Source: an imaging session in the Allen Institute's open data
# Deep visual cortex answers pictures weakly when a mouse stops to lick, and again when it sits still

A few deep excitatory neurons in this mouse's primary visual cortex answered each familiar picture, flash after flash, well enough to identify it 94% of the time. They did just as well after the mouse gave up its task, provided it kept running. But they faltered in two situations. One was brief: the flash that arrived as the mouse stopped to lick up a drop of water lost about 60% of its response, and licking without water weakened flashes too. The other lasted minutes: when the animal sat still the picture cells faded, and as it settled into rest a different set of neurons became active. Other neurons were nearly silent for an hour and then answered one moment of a film every time it played.

All measurements below come from one session in one mouse. Results from other work, and guesses about mechanism, are marked as such.

## The cells and the task

The 122 cells lay 375 µm below the surface, probably in upper layer 5, in a patch about 0.4 mm across. Pyramidal neurons of this layer are known to combine local and thalamic input with cortical feedback, and to send results to other cortical areas and to subcortical targets. Here they carried the calcium indicator GCaMP6f and were imaged 31 times a second. A "response" is the percentage rise in a cell's fluorescence. A "transient" is a single rise well clear of the noise, which probably reflects several spikes. The neuropil, the mesh of axons and dendrites between the cell bodies, gives a pooled view of local activity, and its glow was subtracted from each cell.

The mouse, a 97-day-old male on a running disc, saw a natural picture flashed for a quarter of a second every three quarters of a second. Licking when the picture changed earned water. It knew the eight pictures from 11 earlier sessions, but this was the first day on which flashes were occasionally left out. Five minutes of grey screen came before and after the hour of task, and ten repeats of a 30-second film ended the session.

For 49 minutes the mouse ran almost continuously and caught 143 of 164 changes (87%), while licking at 6 of 24 sham changes. It also licked too early on about two thirds of trials, which postponed the change. Then it quit, and caught only one of the remaining 64 changes.

## Each picture has a few cells, which adapt over seconds

Fifty cells (41%) gave a consistent response of more than 2% to at least one picture, on its first flash or on repeats, beginning 65 to 100 ms after it appeared. These "picture cells" were narrowly tuned. Thirty-six answered only one of the eight this strongly, and each picture recruited between 3 and 12 cells. A preferred picture evoked about 3.5% on an ordinary repeat, and the others 0.1 to 0.2%. The count depends on the 2% line and on removing the neuropil thoroughly: with the lighter standard correction, the shared glow at a picture change makes 120 cells look responsive.

The first flash of a new picture evoked 6.7%, nearly twice the response to a well-repeated one. A slower decline followed the initial drop. In 53 long runs of one picture, the response slid from 4.5% on flashes 4 to 8 to 2.7% on flashes 21 to 40. Depression of the synapses that carry the repeated picture is a likely cause. In other work on this task, a model with depressing synapses matched neurons and mouse errors better than a recurrent network did (Hu and colleagues, 2021, PMC8480767).

The cells did not wear down over the hour. During running, their responses averaged 3.1% in the first 20 minutes and 4.2% in the last 20, although the neuropil's response fell by nearly half; meanwhile the pupil widened and the tissue drifted. Nor did the cells visibly fail when the mouse did. The 21 changes it missed while still working evoked 6.1%, not distinguishably less than those it caught.

## A flash is muted when the mouse stops to lick

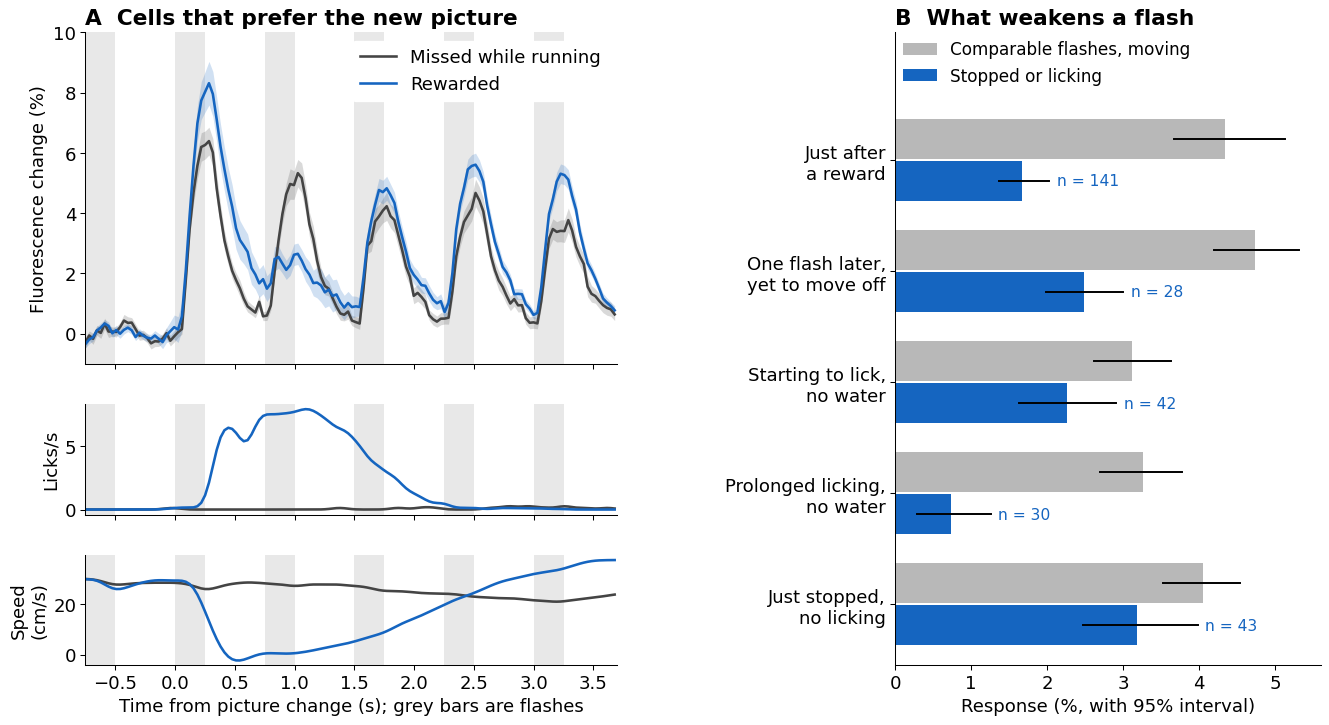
Water arrived about 0.38 seconds after a change, and the next flash came about 0.37 seconds after that, when the mouse had stopped dead and was licking. Picture cells answered this flash with only 1.7%, allowing for the fading tail of the previous response. After a change that the running mouse had missed, the equivalent flash evoked 4.3%. One flash later, 1.1 seconds after the water, the rewarded response was back at 4.4%.

The dip appeared in 47 of the 50 picture cells and in each third of the working period. It cost information: the population identified the picture on 61% of these flashes, against 92% on the following one (chance is 12.5%). Even with no allowance for the earlier response's tail, the signal was halved.

Adaptation is an unlikely cause, because missed changes drove the cells nearly as hard and left no dip. The eye was open, the pupil and gaze were essentially unchanged, and the tissue's average sideways displacement was under a micrometre.

Water was not needed to mute a flash. On 72 flashes during repeated unrewarded licking, picture cells gave 1.6%, half the 3.2% that the same pictures evoked during nearby running. The loss was about a quarter at the start of such licking, and three quarters in seven prolonged episodes. A fresh stop without licking cost only about a fifth.

Recovery also followed what the mouse did. One flash after the dip, the response was 4.7% on the 112 trials when the mouse had begun to move off, but only 2.5% on the 28 when it was still stationary and licking. Stopping to lick can therefore account for much of the dip. Water may deepen it, but the mouse also licked hardest when rewarded, so this session cannot isolate an effect of reward itself.

The neuropil's timing hints at a mechanism. After a reward its response began normally, and at 65 ms was no smaller than after a miss. By 130 ms it had stalled at about a third of the usual height, and it stalled in the same way during unrewarded licking. My guess is that input still reaches the cortex, but that a brief wave of inhibition, or a withdrawal of excitatory support, stops the local circuit from building on it. Electrical recordings from other mice in this task found that modulation around reward is mostly suppressive, especially in primary visual cortex, though there too reward was hard to separate from licking (Souza and colleagues, 2026, PMC13752079).

## Quitting leaves the picture cells intact, but sitting still does not

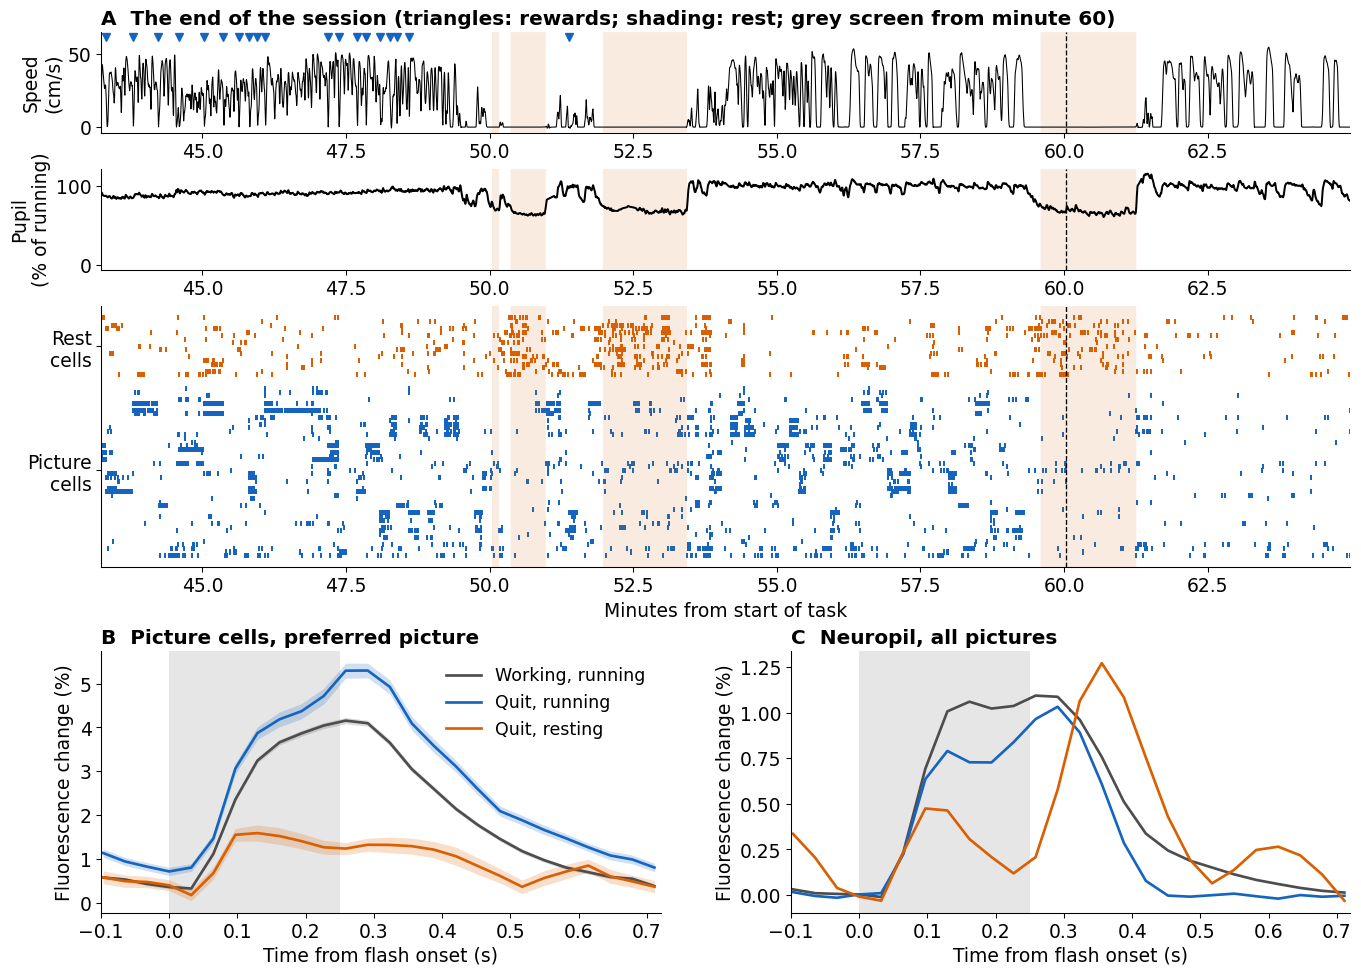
After quitting, the mouse alternated between running and sitting still, which separates interest in the task from bodily state. While it ran and ignored the pictures, picture cells answered repeats with 4.2%. This was about the same as in the last ten minutes of work, and above the average for the whole working period shown in the figure. The population identified the picture on 96% of flashes, and changes still stood out, at 5.7%. The signal needed for the task was present even though the mouse no longer acted on it.

In three main bouts, totalling nearly four minutes and extending into the grey screen, the mouse rested: it was motionless, and its pupil shrank to about two thirds of its running diameter. The response fell to 1.2% and identification to 44%. The eye stayed open and pointed in much the same direction, though the lids narrowed slightly.

Most of the lost response went with stillness itself, not with the small pupil. The response collapsed within about three seconds of a stop. During stillness with a wide pupil it was already down to 1.6%, although the picture could still be identified on about three quarters of flashes.

Rest also changed the shape of the neuropil's response. During running it rose and held a plateau through the flash. At rest it made a small peak at 0.10 seconds, fell almost to baseline while the picture was still on the screen, and surged at 0.36 seconds, after the picture had gone. A faint third bump followed near 0.6 seconds. This could be a circuit ringing at about four cycles a second, with each burst followed by inhibition and rebound. It could also be an unmasked response to the picture's disappearance; with only one flash duration, the two cannot be separated.

Other work shows that cholinergic axons in cortex stay active during locomotion and that noradrenergic axons track rapid pupil dilations (Reimer and colleagues, 2016, PMC5105162). Losing this drive is a plausible reason why responses at rest start but are not sustained. Neither transmitter was measured here.

## Rest has its own cells

The circuit did not simply go quiet. As picture cells dropped from 3.3 to 1.4 transients a minute, 17 cells (14%) went the other way, from 1.2 during running to nearly 7 at rest. Shifting the behaviour in time typically yielded only six such cells by chance. Few of the 17 were picture cells.

These "rest cells" kept their preference on the later grey screen, which played no part in selecting them, though its 70 seconds of rest continued the last bout. There they produced 3.1 transients a minute at rest and 0.9 during running, while the remaining cells produced 0.8 and 0.9. Like other cells at rest, they tended to fire on brief waves in the neuropil, typically 2 to 3% high. On the grey screen such waves came 0.68 times a second at rest and 0.05 times a second during running. The tissue moved less at rest, so shaking is an unlikely source.

Rest thus changed which deep neurons were active. I would guess that rest cells are the ones most easily recruited by the synchronous input of a drowsy cortex. If they project to different targets from the picture cells, rest would also redirect this layer's output, but their projections are unknown.

It is tempting to see the dip during licking as a moment of rest, since the neuropil's response stalls at the same early point in both. However, the pupil had not shrunk at the muted flash, the large late surge was missing, and the rest cells did not switch on. The two may share a brake without being the same state.

## A few cells climb when the screen stays blank

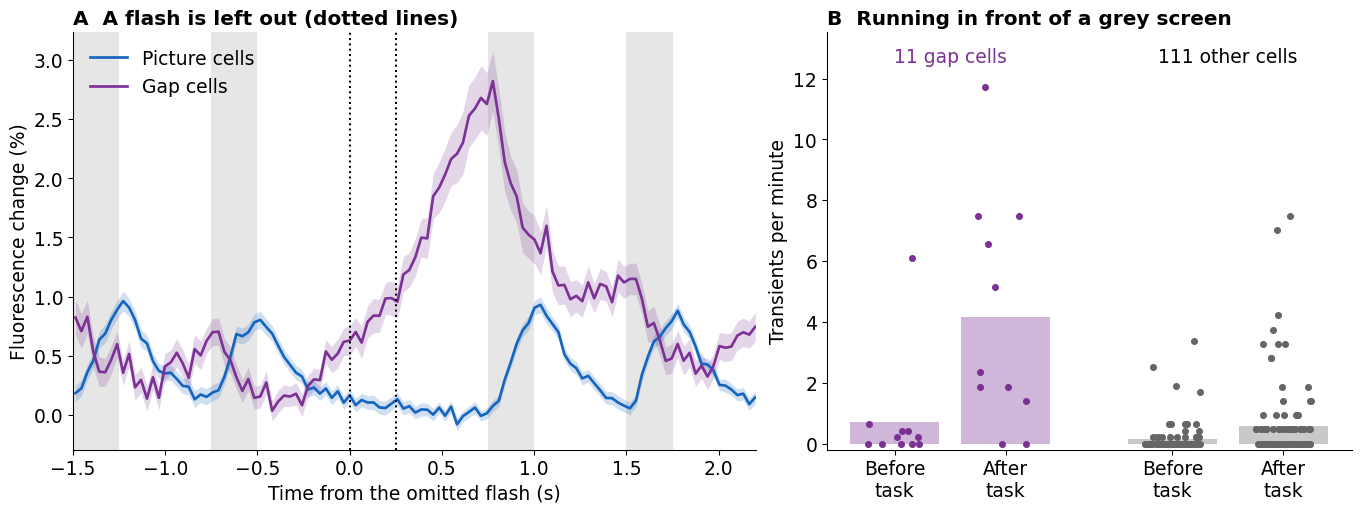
When a flash was left out, the picture cells as a group did nothing. Eleven cells (9%) instead climbed until the next flash cut them off. The climb was small in most of these "gap cells", with a median of 0.7%, but reached 8.5% in one, which supplies about half of the plotted average. Cells picked on half of the 185 omissions climbed equally on the other half.

The climb need not signal surprise. In four cells, including the two strongest, it clearly began in the ordinary gap, before the missing flash was due. Eight of the 11 cells were on average pushed down by pictures, compared with 20 of the other 111. They were also unusually active when the mouse ran in front of the final grey screen, where no flash was scheduled. There they produced 4.2 transients a minute against 0.6 for the others, or 42% of all transients.

The simplest account is that pictures inhibit these cells and an omission gives them longer to escape. Spike recordings in this task likewise show ramps that pass uninterrupted through the omitted flash (Nitzan and Buzsáki, 2025, PMC12094227). Inhibitory neurons of the VIP class also ramp during omissions (Garrett and colleagues, 2020, PMC7043888), and might release the gap cells by silencing other inhibitory neurons.

One observation complicates this. The first 21 omissions the mouse had ever seen produced almost no climb, 0.2% on average. The climb grew to about 2.5% late in the working period, and the growth survives without the strongest cell. It could reflect learning or expectation, or a slow change in arousal or excitability, since the pupil and activity in the ordinary gaps grew too. After the mouse quit, the climb fell to 0.7%, mainly because the strongest cell faded and because the climb vanished when the mouse sat still. During running, the other gap cells kept about two thirds of theirs.

The mouse itself did not treat a missing flash as a change. It licked at 1 of 85 omissions that fell when a change was possible. But it licked at 46% of the returning flashes, against 13% of ordinary repeats. Picture cells answered the returning flash a little more strongly (4.3% against 3.5%), so partial recovery from adaptation may have made an old picture seem new.

## Before the task, a grey screen leaves most cells silent

In the opening five minutes of grey screen, 93 of the 122 cells produced no detectable transient, although the mouse ran for 96% of the time. Running magnified responses to pictures but did little to drive these cells on its own. After the task, about two thirds of the cells were active on the same grey screen, and activity during running was more than four times higher: 0.90 transients per cell per minute against 0.19. Measurement noise was unchanged. The pupil was about 40% wider, however, and the tissue had drifted, so the increase cannot be credited to the hour of experience.

Spontaneous activity bore little trace of the pictures. During running after the task, cells that preferred the same picture were scarcely more correlated than cells that preferred different ones (0.010 against 0.008), and the same held before the task. A small difference appeared at rest (0.036 against 0.021), but it comes from only 70 seconds and is no more than a hint. The groups that represent each picture may be assembled mainly by their visual input, though a few minutes of such sparse activity could hide weak coupling.

## A film wakes cells that the task never reached

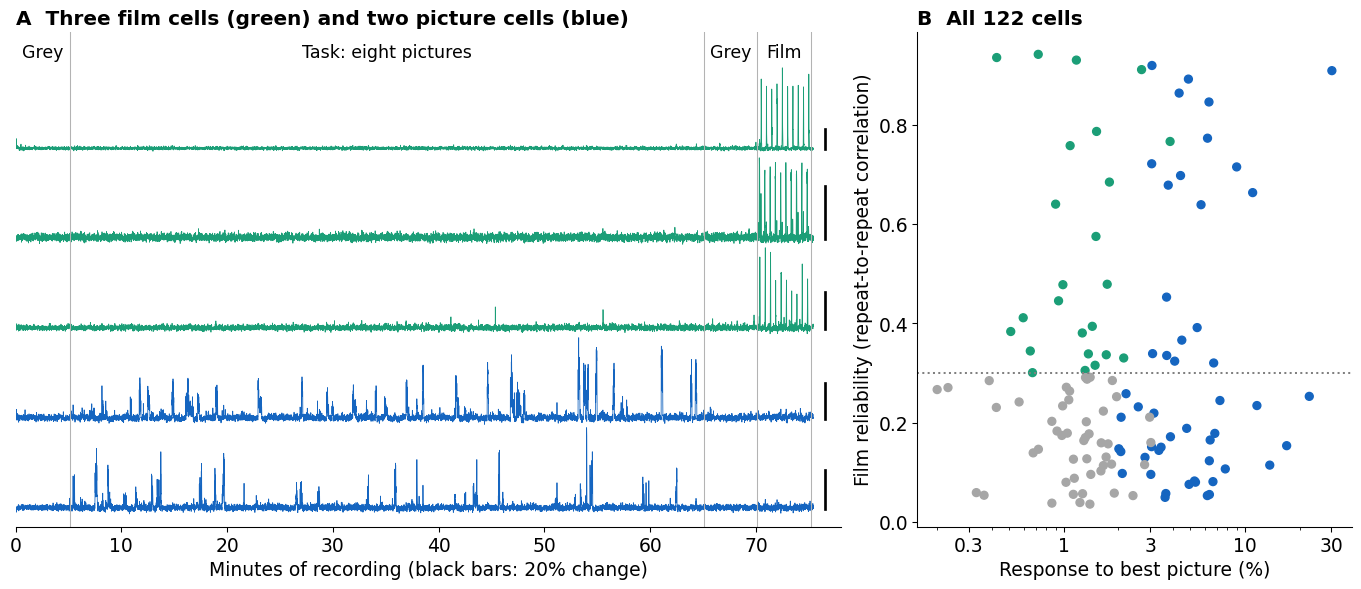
Forty-three cells (35%) followed the film reliably, meaning that their activity correlated above 0.3 from one repeat to another. They were typically active for about 1.3 seconds of the 30, with a median peak of 24%. A cell's best picture response said nothing about its reliability in the film (rank correlation 0.01). Nineteen of the 50 picture cells (blue in the figure) followed the film, and so did 24 (green) of the other 72.

The quietest cells changed most strikingly. Twenty-three cells produced fewer than 15 transients in the whole hour of task, averaging 0.1 a minute. During the film they averaged 3.2, about as many as the other cells, and 13 of them followed it reliably. Some were small and faint and may be dendrites, but others were clear cell bodies. Two cells that had managed one transient between them during the task responded on all ten repeats. Drift into focus or rising arousal is unlikely to explain this. The same 23 cells produced only 0.17 transients a minute during late, wide-pupilled running in the task, and 0.45 on the grey screen immediately before the film.

Probably these neurons need a particular combination of shape, position and motion that eight still pictures never supplied. The film was also less practised than the pictures, so novelty may contribute.

Forty-eight cells (39%) met neither the picture nor the film criterion, though 17 of those were rest cells or gap cells. Cells are found by their activity, so a neuron that stayed quiet through the task was likely to be counted only if the film woke it. Wholly silent neurons are missing, and the share of quiet neurons that a film can wake is unknown. But in this patch of deep cortex, an hour of silence did not prove that a neuron was not visual.

